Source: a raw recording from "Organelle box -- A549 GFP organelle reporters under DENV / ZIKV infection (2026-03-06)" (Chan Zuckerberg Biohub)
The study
Live A549 human lung adenocarcinoma cells, each well carrying one GFP-tagged organelle marker, were imaged in 3D every 6 h on a spinning-disk confocal, either uninfected or after Dengue or Zika virus was added.

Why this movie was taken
It is one of many fields in a survey of organelle reporters under infection, and was not chosen for what it shows. This field is from Dengue well C4; the same marker was also filmed with Zika virus (well D4) and uninfected (wells A4, B4). Left panel, grey: GFP-tagged ATG101, a marker for autophagosome formation sites, as a maximum projection that may not span the cells' whole depth (gamma 0.7; the brightest parts can saturate). Right panel, grey: label-free phase of the same field, one plane. 0.353 µm per pixel. Only 4 frames, at 0, 6, 12 and 18 h after the first; filming began a few hours after virus was added, dose not given. No channel reports which cells are infected. Cells can move, divide or detach unseen between frames. Bleaching, drift and focus are not corrected.

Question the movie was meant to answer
Do the distribution and brightness of GFP-ATG101, and the shape and number of the cells, change over 18 h in a Dengue-exposed well, and if so how?

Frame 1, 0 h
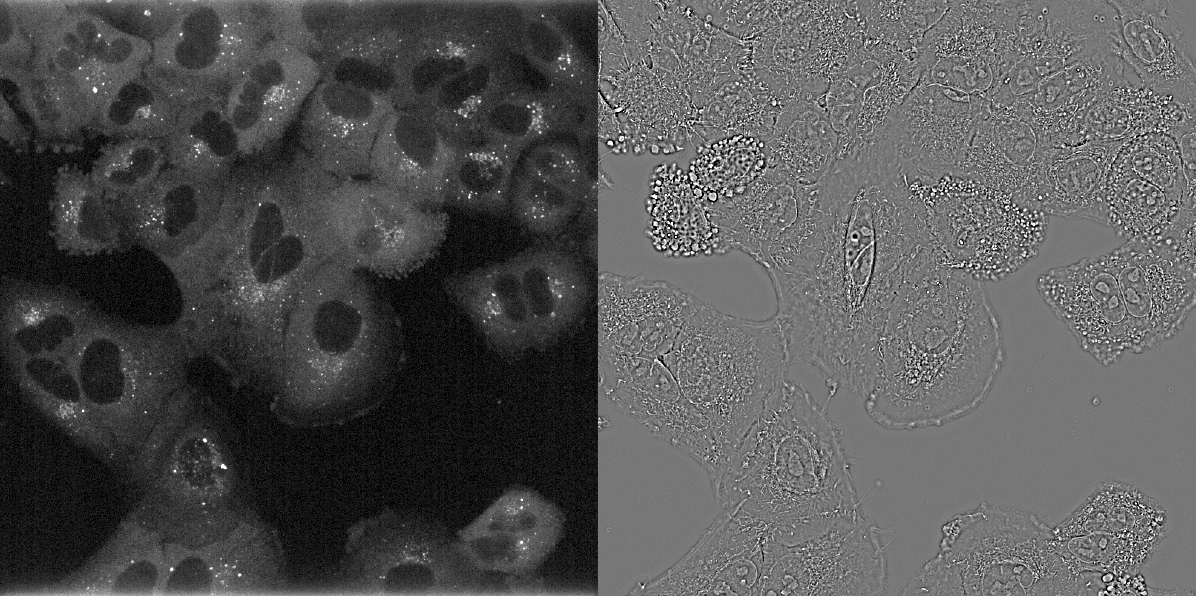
These A549 lung epithelial cells carry GFP-tagged ATG101, which partners ATG13 in the ULK1 complex that starts autophagy. In well-fed cells mTORC1 keeps this complex inactive and mostly cytosolic; stress or starvation gathers it with FIP200 at ER-associated sites, where autophagosomes form as brief puncta. Dengue virus replies on remodelled ER membranes for replication, and in other work it drives autophagy of lipid droplets [PMC3185800] while cleaving FAM134B, which blocks turnover of the ER itself [PMC7670425]. The experiment asks whether infection shifts ATG101 between these pools and harms the cells.

At this first time point, a few hours after virus was added, most ATG101 is diffuse in the cytosol and kept out of the nuclei, which appear as dark voids. Most cells also hold small puncta, often clustered on one side of the nucleus, probably near the Golgi and centrosome. Some may be true initiation sites, but lysosomal autofluorescence or tagged protein held in lysosomes could look similar. Uninfected wells show the same pools at this time, so neither is a sign of dengue.

The cells form a loose epithelial patch with open gaps. Most are flat and spread, one extending a broad, smooth lamella into free space, while several have knobbly margins and granular surfaces. The reporter fills the marginal knobs, so they are probably blebs of living cytoplasm rather than attached debris. Uninfected cells carry them too, so they belong to this culture, perhaps to recent plating or handling. Several cells have two or lobed nuclei. Nothing shows which cells are infected.

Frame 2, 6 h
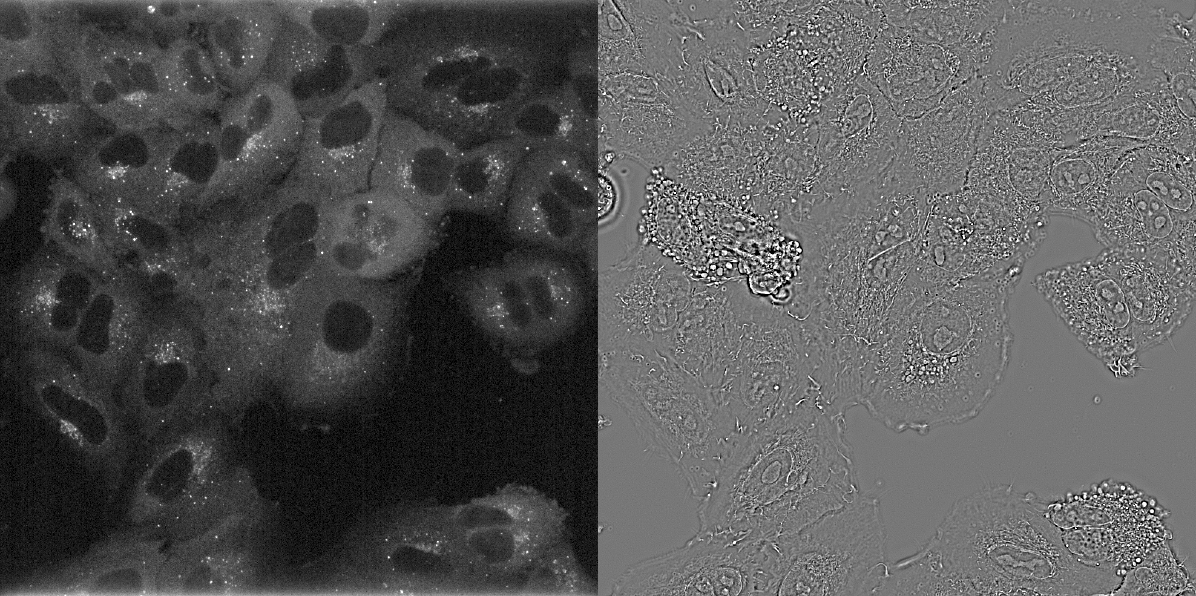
The epithelial patch has filled most of the gap on its left: neighbouring cells, including a group with several closely packed nuclei, have spread or crawled into the bare space, and more nuclei now lie there. Bare ground in the field falls from about 21% to 16%. Migration and spreading probably explain most of this, though unseen divisions could contribute. A strip at the left margin stays bare, holding one rounded cell that may be in mitosis or detaching. The larger gap on the right stays open, and the cell with the broad lamella has barely moved.

ATG101 shows no clear redistribution. It remains mostly cytosolic, its punctate share is unchanged at about 4% of the signal, and its puncta still cluster beside nuclei, even in cells that have moved. Initiation sites usually last only minutes, so these clusters probably mark a zone of repeated assembly or a longer-lived compartment such as lysosomes; 6 h sampling cannot separate the two.

The knobbly cell bordering the lamella cell now appears smoother, so this surface state may be reversible. At the left the knobbly surface persists over cells that keep their nuclei and puncta, beside a compact blebbing mass with no matching concentration of reporter, which may be a dying cell or shed membrane. Neither change can be assigned to dengue.

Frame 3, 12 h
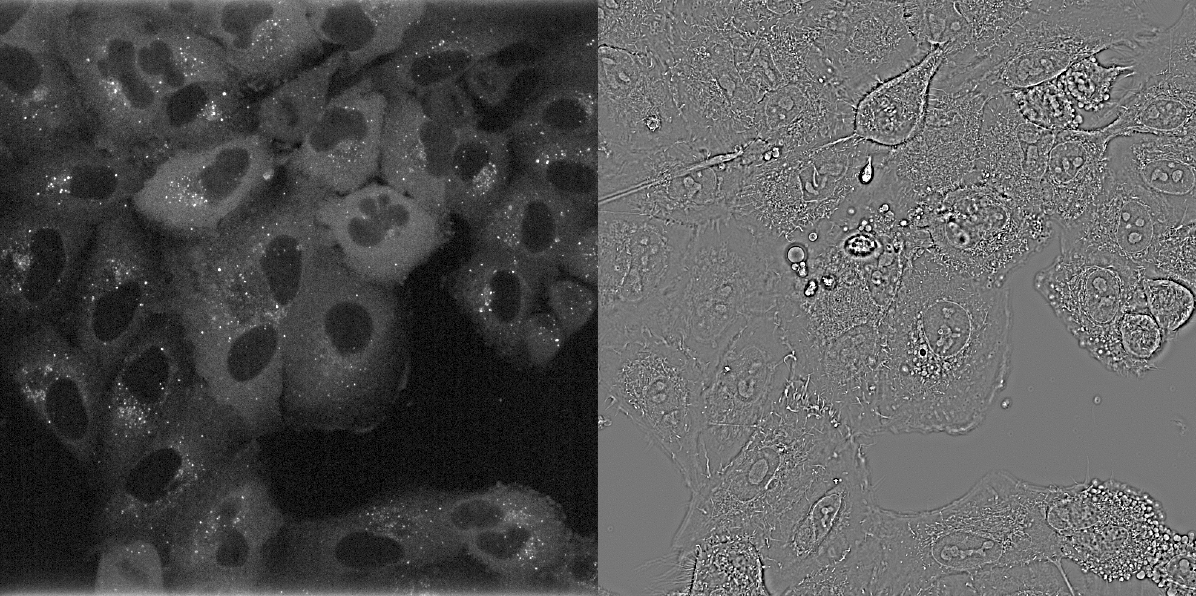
The sheet keeps spreading and turning over while its overall ATG101 pattern holds. Cells have filled the bare area at the left margin, and those along the bottom have spread until they bridge the lower gap; the main gap remains. The knobbly surface and compact mass at the left are gone. Flat cells with ordinary nuclei and puncta now lie there, with rounded fragments nearby, so the knobbly cells may have flattened while the mass broke up; death of one cell, detachment or crawling away is also possible. Elsewhere, one cell has pulled into a teardrop with a long thin process, and another near the upper right is shrunken and ragged.

The right-hand island shows the clearest evidence of division. Its two side-by-side nuclei are now one, and two small, smooth, rounded cells sit beside it. Probably one of two adjoining cells divided, leaving these daughters. A cell at the bottom edge has also rounded up on retraction fibres, with bright, diffuse reporter, few puncta and an indistinct nucleus; it may be in or near mitosis.

ATG101 still forms juxtanuclear puncta in a diffuse cytosolic pool. Two compact cells are bright throughout, probably because they are thicker or express more reporter. One keeps its cluster of puncta. The other, probably the formerly knobbly neighbour of the lamella cell, has a many-lobed nucleus and has lost most of the cluster that lay over it. The retracted cells show no burst of puncta, so shape change is not visibly coupled to ATG101 recruitment. Uninfected fields also spread and hold cells that round up.

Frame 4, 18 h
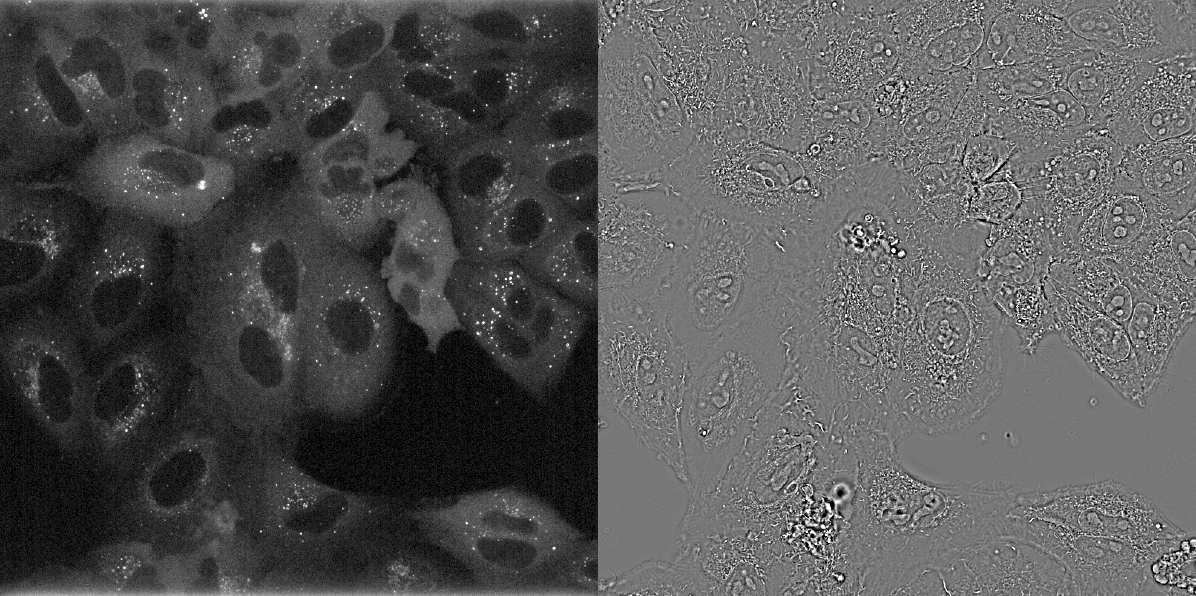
The sheet continues to close, leaving about 11% of the field bare. Right-hand island cells have flattened and advanced. The rounded pair is gone and the island now has three flat, nucleolated nuclei where it had one beside the pair, which fits two daughters respreading after division. A bright ragged cell with a lobed nucleus now lies between the island and the lamella cell. It may be the compact lobed-nucleus cell, but a multilobed cell just behind fits as well. Beside them, small cells have pulled away from their neighbours, leaving fine retraction fibres and narrow gaps. The teardrop and shrunken cells are also gone, through recovery, migration or loss. At the bottom, a granular mass with a patch of diffuse reporter but no clear nucleus sits where a narrow cell with bright puncta stood. That cell probably died, though it could have moved away. The field remains well populated.

ATG101 stays mostly cytosolic, yet some cells now hold more conspicuous puncta. They lie on several sides of the lamella cell's nucleus, are larger and more numerous in the island cells, and form dense clumps between the central pair of nuclei. Across the field bright puncta per cell area rise by about a fifth, but uninfected fields rise by about 10 to 28% over the same interval, so no dengue-specific response is detectable. This could mean more initiation sites, slower disassembly or lysosomal accumulation as the culture ages or crowds; focus may contribute. One clump borders granular debris, so engulfed or autofluorescent material is possible. The diffuse pool shows no field-wide shift.

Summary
ATG101 helps build the ULK1 complex, which starts autophagosomes at ER-associated sites. It stays mostly in the cytosol unless stress or nutrient loss activates the complex. In these A549 cells it remained mainly cytosolic and excluded from nuclei for 18 h, with puncta usually clustered beside nuclei. Uninfected fields show the same pattern.

Meanwhile the loose sheet spread and turned over, and bare ground fell from about 21% to 11% of the field. By 6 h cells had filled most of the left-hand gap, and by 12 h they bridged the bottom. At 18 h the main right-hand gap was narrower but open, and bare ground remained at lower left. A knobbly surface and compact mass seen at 6 h had given way at 12 h to flat cells with rounded fragments nearby. At the bottom, a narrow cell seen at 12 h was replaced by a granular mass at 18 h, probably through death. The island had two nuclei at 0 and 6 h, one plus a small rounded pair at 12 h and three at 18 h, so one of its cells probably divided. By 18 h puncta were more conspicuous in some cells, including the lamella cell and island cells. They could be initiation sites, lysosomal accumulation or autofluorescent material.

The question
Largely answered for this field; dengue's effect only partly. From 0 to 12 h, GFP-ATG101 keeps the same overall distribution, with about 4% of its signal in puncta. At 18 h this reaches about 5%, and bright puncta per cell area rise by about a fifth from 12 h. Uninfected fields also rise, by about 10 to 28%, so the change is not specific to dengue. The lamella cell's rise partly restores a level it had at 0 h. Diffuse brightness differs between cells but shows no common rise; thickness, expression, bleaching and focus confound it.

Cell shape changes in all intervals: spreading dominates, with local blebbing, retraction, a probable division and a probable death. Spreading, blebbing and rounding also occur in uninfected wells. The field stays well populated, but lobed nuclei and migration across its edges prevent a reliable count. No dengue effect is visible against three fields from two uninfected wells. A small effect, or one confined to infected cells, is not excluded; that needs replicate wells and infection labels.

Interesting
1. The lamella cell holds conspicuous phase granules beside its nucleus through 12 h, coarsest at 12 h. They are less evident at 18 h, when puncta reappear on several sides of the nucleus, many of them away from the granules. Lipid-droplet turnover by autophagy is one possibility [dengue does this in other work, PMC3185800], but the separation argues against it, and focus may contribute. Low confidence; test with lipid-droplet, LC3 and LAMP1 labels, plus dengue staining.

2. The knobbly surface may be survivable. The lamella cell's neighbour smooths by 6 h, and a two-nucleus cell at lower right, probably the same one throughout, is studded at 6 and 12 h but flat at 18 h. Reporter fills the marginal knobs, favouring reversible blebbing over attached debris, and uninfected cells show them too. Moderate confidence; test with minute-scale imaging of membrane, annexin V and caspase reporters.

3. The paired nuclei in the central cell area lie together at 0 and 6 h but apart at 12 and 18 h, with puncta between them at 18 h. A binucleate cell may be repositioning its nuclei around a shared centrosome-Golgi region, or two cells may overlap. Low confidence; test with membrane, centrosome and Golgi markers.

